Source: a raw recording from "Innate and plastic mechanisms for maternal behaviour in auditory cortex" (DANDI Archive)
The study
Mouse pups away from the nest emit ultrasonic distress calls, and virgin females can come to retrieve them while living with a mother and litter. The authors imaged calcium in excitatory or inhibitory neurons of female auditory cortex during tones, recorded pup calls and tempo-morphed calls, asking how much sensitivity to calls is innate and how pup experience and oxytocin shape it.

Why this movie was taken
It is one of many recordings made to compare cell responses across animals and stages (pup-naive baseline, first retrieval, after 5 days of co-housing). This C57BL/6 virgin was co-housed, tested for retrieval every 12 h, and imaged when she had just begun to retrieve. Prototypical calls (most common interval between syllables; session name lists 71b, j6a, 61f) were played; sound times are not stored. In vivo two-photon imaging, one grey panel: inhibitory neurons carry a calcium indicator (type not recorded) and brighten as calcium rises with firing. The clip runs 0-59.14 s, 232 frames, about 0.26 s apart, from raw frames 726-959 of 1220. Three-frame running mean (0.8 s) and slight smoothing blur fast changes; contrast is fixed. No motion or bleaching correction. Scale not recorded; the view may be rotated or mirrored. It was not chosen for its content and may be uneventful.

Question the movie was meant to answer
Do inhibitory neurons in auditory cortex change in brightness while prototypical pup calls are played at this stage, and if so which cells, when and for how long?

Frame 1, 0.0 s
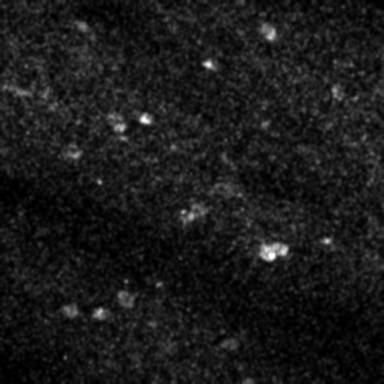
These are inhibitory neurons in the auditory cortex of a living female mouse, a sparse population whose cell bodies sit scattered among unlabelled excitatory cells. In other work, such neurons release GABA onto nearby excitatory cells and onto each other, shaping how strongly, when and how selectively cortex responds to sound. When they fire, calcium enters through voltage-gated channels and the indicator brightens, then dims over roughly a second as calcium is cleared. The experiment asks whether pup calls drive these cells in a virgin that has just begun retrieving, a stage when the balance of inhibition and excitation may be changing.

At this moment roughly fifteen somata stand out from a dim haze, probably out-of-focus dendrites and axons. Two or more touching cell bodies form the brightest group, and a few isolated cells also shine strongly. Several fainter cells look like rings, as expected if the indicator fills cytoplasm but is kept out of the nucleus. A thin streak near one edge is probably a neurite, and the darker bands may lie beneath blood vessels. One frame cannot separate recent firing from high indicator expression, so this is only a baseline; the bright cells need not be active.

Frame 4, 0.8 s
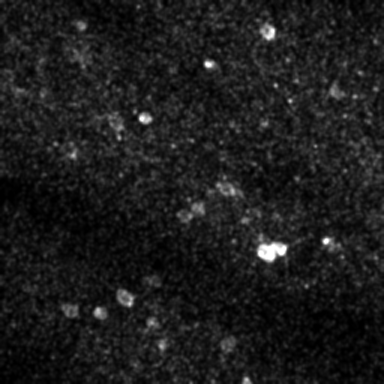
Many of the inhibitory neurons brighten together within the first 0.8 s, as the brain also slips slightly. The touching cells and the bright cell near the upper edge gain about half their signal, the ring-shaped soma in the lower group gains more, and the neuropil haze rises by roughly a tenth. Calcium entry shared across the network, driven by a call or by the animal's movement, could produce this.

Firing alone would not explain everything. The edge neurite fades and a pair of somata beside an isolated bright cell dims, while faint somata and fine puncta appear elsewhere and several cells sharpen into rings. The field also slides sideways by less than a tenth of a soma. In awake mice, small movements of the animal commonly displace cortex by a few micrometres, and a new depth would bring some somata into better focus.

The isolated bright cell hardly changes, so the rise is not universal. With sound times unknown, these rises cannot yet be counted as responses. A rise and decay while neighbouring cells keep their outlines would argue for firing.

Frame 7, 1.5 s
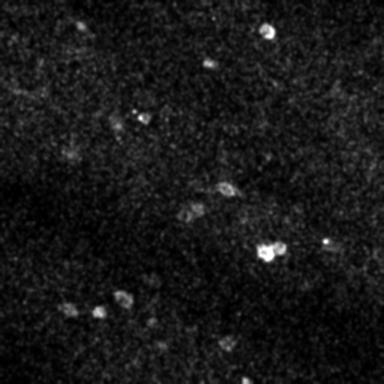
The inhibitory neurons most likely slide through the imaging plane again. Between about 1.0 and 1.5 s, a faint soma and several puncta in the neuropil disappear, two small cells in the lower group fade, and a thin neurite-like streak near one edge becomes clearer. Meanwhile, the elongated soma above the touching cells sharpens into a ring. The isolated cell beside a punctum loses its even fill, leaving one bright side while the punctum strengthens, as expected if the plane cuts it at a different depth.

The touching cells lose part of their earlier brightness, with the smaller one falling more and showing a dim centre. Calcium clearance after firing could produce a decline this fast, but so many neighbours change outline together that displacement is the simpler explanation. This weakens the case for a burst in the earlier rise, without excluding one. The cell near the upper edge stays bright throughout, which may reflect sustained calcium or simply high indicator expression. No call-evoked response can be identified yet.

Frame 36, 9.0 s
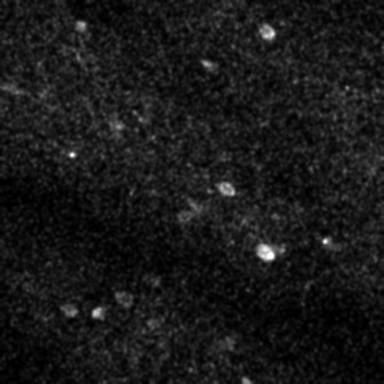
The inhibitory neurons keep shifting in the imaging plane, and a few show slow changes that could be calcium. The elongated soma above the touching pair brightens from about 5 s, is brightest and more evenly filled at 7.7 s, then returns to a dim-centred ring by 9.0 s. Sustained firing followed by calcium clearance could produce this, but its shape also changes and a short process appears beside it at 7.7 s. The bright upper-edge cell climbs modestly from about 3 s and loses roughly a quarter of its signal after 7.7 s while remaining in view, which also suits falling calcium.

The smaller touching cell fades by 3.6 s, jumps back at 5.1 s and is faint again from 6.4 s, while its larger partner stays bright. That brief jump coincides with a small sideways slip of the whole field, so it is probably displacement. The isolated cell that began bright beside a punctum weakens in steps, with a partial recovery near 4 s. Waning activity could cause this, but cell and punctum are both nearly lost by 8.2 s, which needs a new depth. By 9.0 s a diffuse soma has given way to a sharp point as well. Without sound times, no call response can be assigned.

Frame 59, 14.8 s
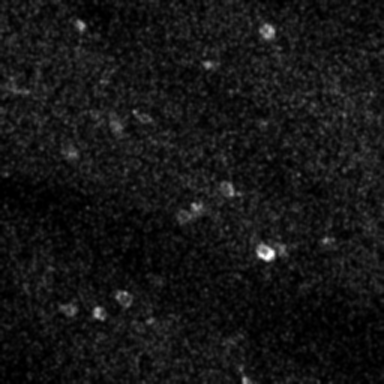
Several inhibitory neurons brighten together around 12.3 s, the clearest candidate for shared firing in this interval. The small soma below the bright upper-edge cell roughly doubles from 9 s to a peak at 12.3 s and has lost most of the gain by 13.3 s. The larger touching neuron gains about a quarter over the same second or so and falls back by 13.3 s, and the elongated soma and one member of the faint pair are also at their brightest here. The field does not slide sideways at this moment, and most of the outlines persist, so a few seconds of firing followed by calcium clearance fits. The haze stays near its usual level, however, so any shared activity is limited to a few cells.

Displacement still contributes. The small soma's rise is confined to one compact end of the cell. By 14.8 s the elongated soma has dimmed with a short process at its side, the small bright spot beyond the touching cells has faded since about 11 s, and the sharp point seen at 9.0 s has become a diffuse soma. No call response can be assigned.

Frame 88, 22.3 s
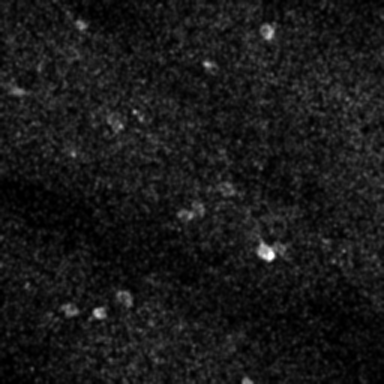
The smaller touching neuron gives the best candidate for brief firing here, but no lasting calcium rise spreads through the inhibitory population. It brightens at 17.4 s, together with its larger partner, and is dim again by 18.4 s, fast enough for a short burst followed by calcium clearance. The elongated soma keeps its ring and side process at 17.4 s, which favours firing somewhat. At 18.4 s, however, that soma becomes a crescent, a process appears above the larger touching cell and the spot beyond the pair vanishes, only to return at 19.7 s, so a depth shift could also have ended the rise.

The small soma below the bright upper-edge cell brightens and dims repeatedly, weakening the earlier suggestion of sustained firing there. By 22.3 s the elongated soma is dimmer and a diffuse soma has shrunk to a point, while the edge neurite has thickened, again suggesting displacement. With sound times unknown, even the 17.4 s rise cannot be linked to a call.

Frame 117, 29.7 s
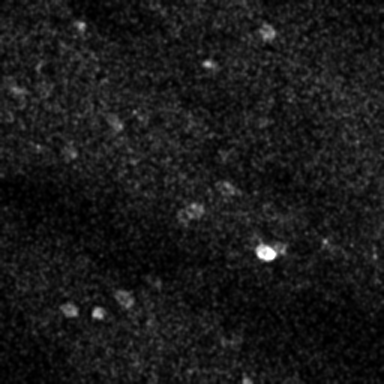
The larger touching neuron now gives the strongest sign so far of sustained firing. Its soma brightens by nearly half between 24.6 and 27.6 s and is still close to that level at 29.7 s, whereas its smaller partner stays dim. The larger soma has a dim centre, probably its nucleus, both at 24.8 s and at 29.7 s, but the surrounding cytoplasm is clearly brighter the second time. A similar cross-section with more signal favours repeated spiking that keeps calcium elevated, though a better-centred plane is still possible.

It does not rise alone. The small soma below the upper-edge cell, the elongated soma and the better-defined member of the faint pair also brighten to a peak near 27 s, but they fall back within about two seconds. Brief shared input could lift all of them, with only the large cell firing on. However, the spot beyond the touching cells recovers over the same seconds and peaks at 26.6 s, and the edge neurite alternates between a streak and a diffuse patch, so the plane is moving too. The upper-edge cell peaks separately near 28.2 s. None of this can be tied to a call.

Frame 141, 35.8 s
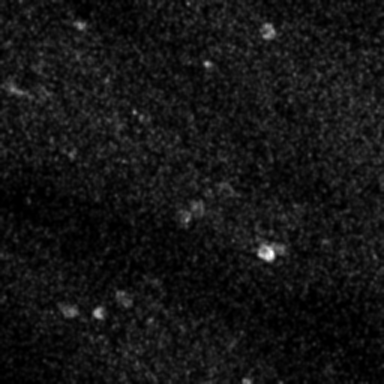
The larger touching neuron is probably coming down from the raised calcium suggested in the last note. Its soma stays very bright through 31.7 s, dims from 32.8 s and by 35.8 s has clearer darker patches inside, while its smaller partner stays about as faint as before. A fall spread over several seconds fits firing that tapers off, with pumps clearing calcium as entry slows, rather than the end of one short burst.

The plane shifts over the same seconds, however, which weakens that reading. The elongated soma, a clear ring at 31.7 to 32.8 s, is barely visible by 33.8 s, and the spot beyond the touching cells vanishes with it. In the faint pair, the better-defined ring passes from one member to the other by 34.8 s, and the large neuron itself becomes brighter on one side. The cell near the upper edge keeps its ring without a lasting rise. One cell may have been active for several seconds, but no population response or link to a call is visible.

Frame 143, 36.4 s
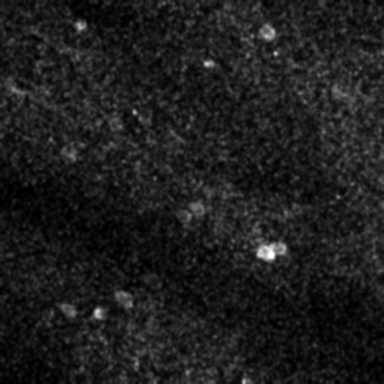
Dendrites and axons across the field are probably entering a shared calcium rise. The neuropil haze grows by more than half between 35.8 and 36.4 s, and it does so nearly everywhere in proportion to how bright each patch already was, with the dark bands gaining least. A stray flash would add the same amount everywhere, and a small depth change would hardly lift every region at once. Synchronous activity, driven by sound, movement or arousal, is the simplest reading.

The smaller touching neuron takes part: it is faint at 35.8 s and about twice as bright by 36.4 s, forming a distinct ring around a dim centre, probably its nucleus. Its larger partner, the small soma below the upper-edge cell and two diffuse somata to its other side rise more modestly. The elongated soma, the small cell beside a punctum and the leftmost lower soma do not, so the change is not a uniform gain in brightness. The plane may also be moving, since a punctum emerges beside the upper-edge cell and the spot beyond the touching cells fades, but the field barely slides sideways. No call can be linked to the rise without sound times.

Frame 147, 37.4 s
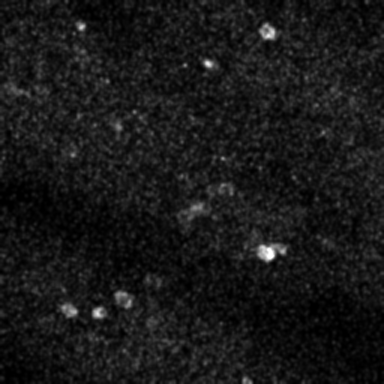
A brief calcium rise probably sweeps through much of the inhibitory population and is over within about a second. The haze peaks at 36.6 s, more than half above its usual level, and is back to it by 37.4 s. Many somata follow: both touching cells peak at 36.6 to 36.9 s, and the small soma below the upper-edge cell and the leftmost soma of the lower group each double to a peak at 37.1 s before fading. The ring-shaped lower soma brightens too, and the upper-edge cell rises and stays raised. The lower somata keep their places and outlines as they brighten and dim, which favours firing over a new depth. The somata peak a fraction of a second after the haze, as expected if inputs are active first or somatic calcium builds more slowly.

The elongated soma, the small cell beside a punctum and the spot beyond the touching cells take little or no part, so the rise is broad but selective. The smaller touching soma opens into a crescent by 37.4 s, so some depth change remains likely there. A call, a movement or a burst of arousal could each drive such an event, and the missing sound times leave them equal.

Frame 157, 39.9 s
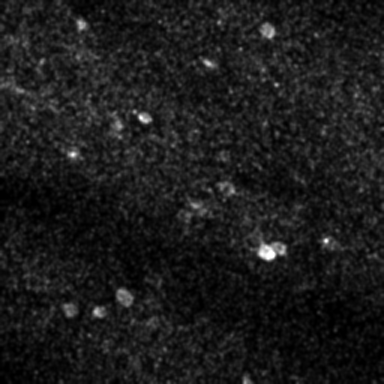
The small inhibitory neuron beside the punctum fires a burst, the most convincing single-cell event so far. It is the same cell that was bright when the clip began and had faded by 9 s. Its soma is barely detectable at 37.9 s, has a faint outline by 39.2 s, and from 39.4 s, with that outline unchanged in size and position, triples in brightness by 39.9 s while the punctum beside it stays constant. A jump within half a second inside a fixed outline is what calcium entering through voltage-gated channels during a run of spikes should look like.

It is not entirely alone. The haze begins to climb again by 39.9 s, the diffuse soma with a sharp point doubles since 38.9 s, and the smaller touching neuron regains a ring. A second wave of shared activity, weaker than the one just past, may therefore be starting. Earlier in this interval the spot beyond the touching cells returned and gained a dim soma beside it, so the plane did shift by 39 s, before the jump. The larger touching neuron shows no clear new rise. Without sound times, a call is only one possible trigger.

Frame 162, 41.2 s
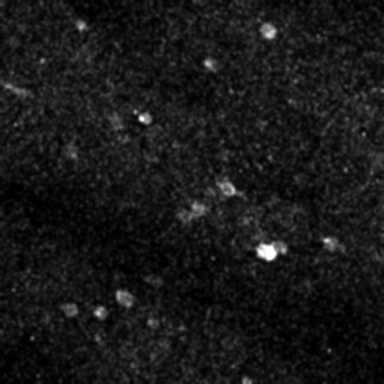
The burst in the small neuron beside the punctum peaks as part of a wider, short-lived rise. Its soma reaches about four and a half times its resting signal at 40.5 s and has lost more than a third of that by 41.2 s, while its outline and the neighbouring punctum hold steady. Rise and early fall inside an unchanged outline fit a run of spikes followed by calcium clearance better than a change of depth, although the soma begins to look brighter on one side.

The haze peaks at 40.2 s, about a quarter above its usual level. The diffuse soma with a sharp point and the smaller touching neuron peak at 40.2 to 40.5 s, and the ring-shaped and rightmost cells of the lower group peak near 40.7 s. The larger touching neuron brightens too and remains high. Most of these fall again by 41.2 s, so this looks like a second, weaker population event, with the small cell its strongest participant. The elongated soma instead brightens steadily and sharpens into a ring with a side process, which could be better centring, firing or both. A call could have triggered the event, but so could movement.

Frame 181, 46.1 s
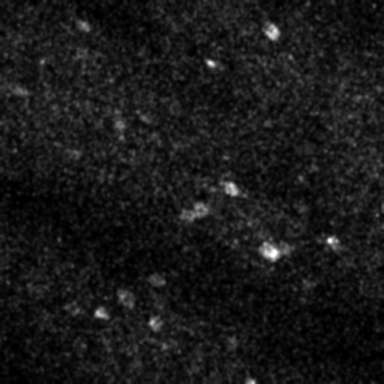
The small neuron beside the punctum completes its calcium transient. It holds a plateau to 42.0 s, then falls to near its resting level by 43.3 s, and a faint soma of the same size stays visible beside a clear punctum through 44 s. A signal that falls inside a persisting outline is best explained by spiking that ends and calcium that is then cleared.

Two other neurons peak at 42.2 s. The elongated soma gains about half again from 41.2 s, fills in, and drops back to a steady ring by 43.0 s, a probable burst of its own. The larger touching neuron reaches one of its highest levels of the clip and then declines over several seconds to become dimmer and patchier by 46.1 s, as tapering firing with calcium extrusion would allow. The haze is low throughout, so these late peaks belong to individual cells.

From 45.6 s the whole field slides sideways, by about a sixth of a soma at 46.1 s. The rightmost small cell of the lower group appears as the leftmost soma fades and the faint pair resolves into two rings, so these changes are mainly displacement, probably from the animal moving. No call response can be assigned.

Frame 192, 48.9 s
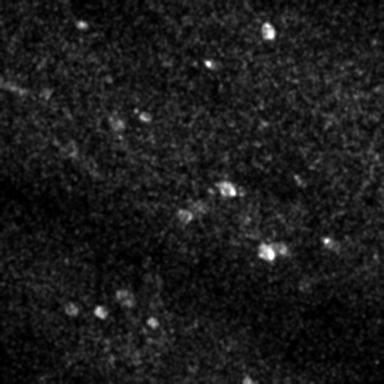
The brain makes its largest sideways excursion of the clip, and several inhibitory neurons brighten during it. The field slides by about a quarter of a soma at 47.1 to 47.6 s and is nearly back by 48.9 s, most likely because the animal moves. Over these seconds the upper-edge cell reaches its highest signal so far, one member of the faint pair becomes a strong ring, the smaller touching neuron roughly doubles at 47.1 s, and the haze stays moderately raised. Movement can do two things at once here: it changes the plane, and in other work VIP inhibitory neurons of auditory cortex are activated during movement (PMC6751373). The movie cannot separate these.

The elongated neuron brightens sharply by 48.4 s, after a dip at 47.6 s, and stays bright at 48.9 s. Calcium entry during a burst can act this fast in a soma already in view. Yet the field is sliding back at that moment, small processes appear beside the cell and the spot beyond the touching cells recovers, so recentring could explain much of it. The larger touching neuron stays low for most of this interval. No call response can be assigned.

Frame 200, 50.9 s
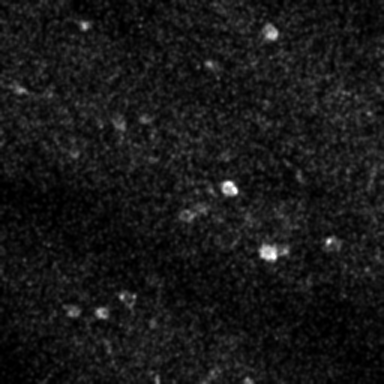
The elongated inhibitory neuron now makes a stronger case for sustained firing. Bright since 48.4 s, its soma stays bright through 50.9 s even as its cross-section tightens into a compact ring around a dim centre, probably the nucleus, and the small process on one side fades. Signal that outlasts a change in cut suggests calcium held up by repeated spiking, so displacement alone looks less sufficient than in the last note. A better-centred soma could still account for part of it.

Most other cells move the opposite way. The upper-edge cell loses about a third of its signal after 49.7 s and becomes rounder, the rightmost lower cell fades from 49.2 s, the small soma below the upper-edge cell dims by 50.7 s, and the haze returns toward its usual level. Activity raised around the movement may be subsiding, leaving the elongated cell as the exception. The plane keeps shifting, however, with a second, smaller sideways slip beginning near 50.2 s as the lower ring-shaped cell becomes angular and a ring-like soma shows beside the spot beyond the touching cells. The larger touching neuron stays bright without a matching rise. Without sound times the elongated cell's activity cannot be tied to a call.

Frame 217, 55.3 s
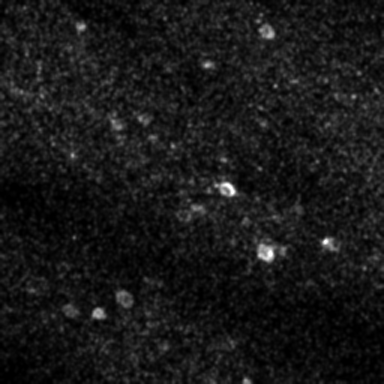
The elongated inhibitory neuron probably stops firing and then becomes active again. Its soma dims by 51.7 s and stays a weaker ring through 52.5 s, so the outline survives the fall, as expected when calcium is cleared from the cytoplasm. After an uneven partial recovery at 53.3 s and a weaker ring at 53.8 s, it brightens by 54.5 s and again by 55.3 s, to about half again its low. A second run of spikes could do this while the dim centre, probably the nucleus, stays visible. The spot beyond the touching cells is already bright at 53.8 s, when the elongated soma is at its weakest, so the two no longer move together as simple recentring might predict.

Displacement still contributes: the field drifts back from its sideways slip until about 53 s, the side process is clear again at 55.3 s, the lower angular cell regains a full, rounded outline, the leftmost lower soma fades and the edge neurite nearly dissolves. In the faint pair, one member's ring weakens after 54.5 s.

The larger touching neuron stays bright without a matching rise, its partner stays faint, and no population response appears. Whether calls drove the elongated cell cannot be determined.

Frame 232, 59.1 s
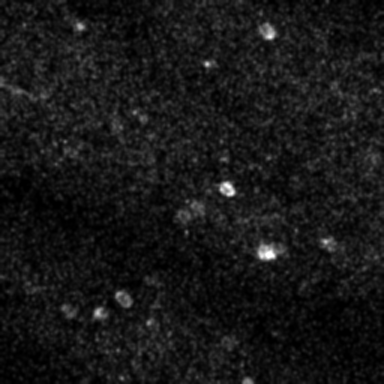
The elongated inhibitory neuron probably keeps its calcium raised to the end of the clip. Its soma peaks near 56.3 s and stays bright around a dim centre to 59.1 s, even though its side process is gone by 56.6 s. Repeated spiking would hold the signal up like this, but a well-centred, strongly labelled cell would look similar.

The larger touching neuron fills in by 57.9 s, then becomes flatter and brighter along one side by 59.1 s. Its partner shows as a faint patch at 57.3 to 58.4 s. Added firing is possible, but the plane is still shifting: the lower ring-shaped cell blurs at 56.6 s and regains its ring by 57.9 s, the edge neurite returns as a streak, and the spot beyond the touching cells fades at 59.1 s while its soma remains.

Across the clip, the small neuron beside the punctum gave the cleanest transient, near 40 s, and the elongated and larger touching neurons plausibly fired for seconds at a time. Brief shared rises near 0.8, 36.9 and 40.4 s involved many cells and the haze, but none lasted. Without sound times no change can be assigned to pup calls.

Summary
Inhibitory neurons in auditory cortex release GABA onto excitatory cells and onto each other, and in other work this shapes the strength and timing of sound responses. Spiking lets calcium in and the indicator brightens; clearance dims it. Here, about fifteen somata mostly changed one or a few at a time, with brief shared rises but no lasting one.

The clearest event is in the small upper neuron beside a punctum: it rose to about four and a half times its resting signal at 40.5 s and was back by about 43 s, within an unchanged outline. The larger touching neuron probably fired for several seconds, rising from 24.6 to 27.6 s and declining after about 32 s, with another peak at 42.2 s. The elongated neuron peaked at 42.2 s, brightened again at 48.4 s, dimmed near 52 s, recovered by 54.5 s and stayed bright to 59.1 s.

Near 36.6 s the haze, probably neuropil, rose more than half above its usual level, and many somata peaked within half a second of it. A weaker shared rise peaked at 40.2 to 40.7 s, and another opened the clip. Brain movement also shaped the picture: the field slid sideways by up to a quarter of a soma between 46 and 48.5 s, and rings, processes and puncta came and went as the plane changed depth. Firing remains an inference throughout.

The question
This movie answers the question only partly. Individual inhibitory neurons do change brightness: the small upper cell for about three seconds near 40 s, the larger touching cell over roughly 25–33 s and again near 42 s, and the elongated cell near 42 s and from 48.4 s to the end with a dip near 52 s. The small upper cell is the strongest case, because its outline is visible before, during and after the rise while the punctum beside it stays constant. Many cells also brightened together for about a second near 0.8, 36.9 and 40.4 s. Depth shifts could still explain part of the slower events.

Whether calls caused any change is not answered, because sound times are missing. One animal at one stage also cannot show an effect of retrieval experience. Small or suppressive responses could also have gone unseen.

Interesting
1. The elongated neuron is hard to see at 36.4 s, forms a bright ring by 42 s and is bright for seconds at a time from 48.4 s. It may switch into a persistently active state, through arousal or reduced inhibition. Confidence is low: over the first 38 s it fades along with the spot beyond the touching cells, which suggests slow depth drift, although later the two part company. A calcium-independent marker in the same cells, with sound times and pupil tracking, would test this.

2. The touching neurons brighten together in the brief shared events, but only the larger stays raised after 27 s. They may share fast input and differ in sustained drive. Subtype is a weak explanation, since one slice study found electrical coupling as likely between fast-spiking and regular-spiking interneurons as within each class (PMC5511827). Confidence is low, since depth affects each differently. Volumetric imaging, then subtype staining or paired recording, would help.

3. The haze near 36.6 s rises in proportion to local brightness across the field, with many but not all somata following, so shared dendritic and axonal calcium is more likely than a depth change. Another recording of this mouse at the same stage, rec_15980896, shows larger haze bursts at 1.0, 21.5, 31.7 and 52.2 s, spaced by about 10 or 20 s. That regularity hints at a timed drive such as sound, but this clip has no clear rhythm. Confidence is moderate for shared activity and low for a call response. Sound times with locomotion or face video would decide.

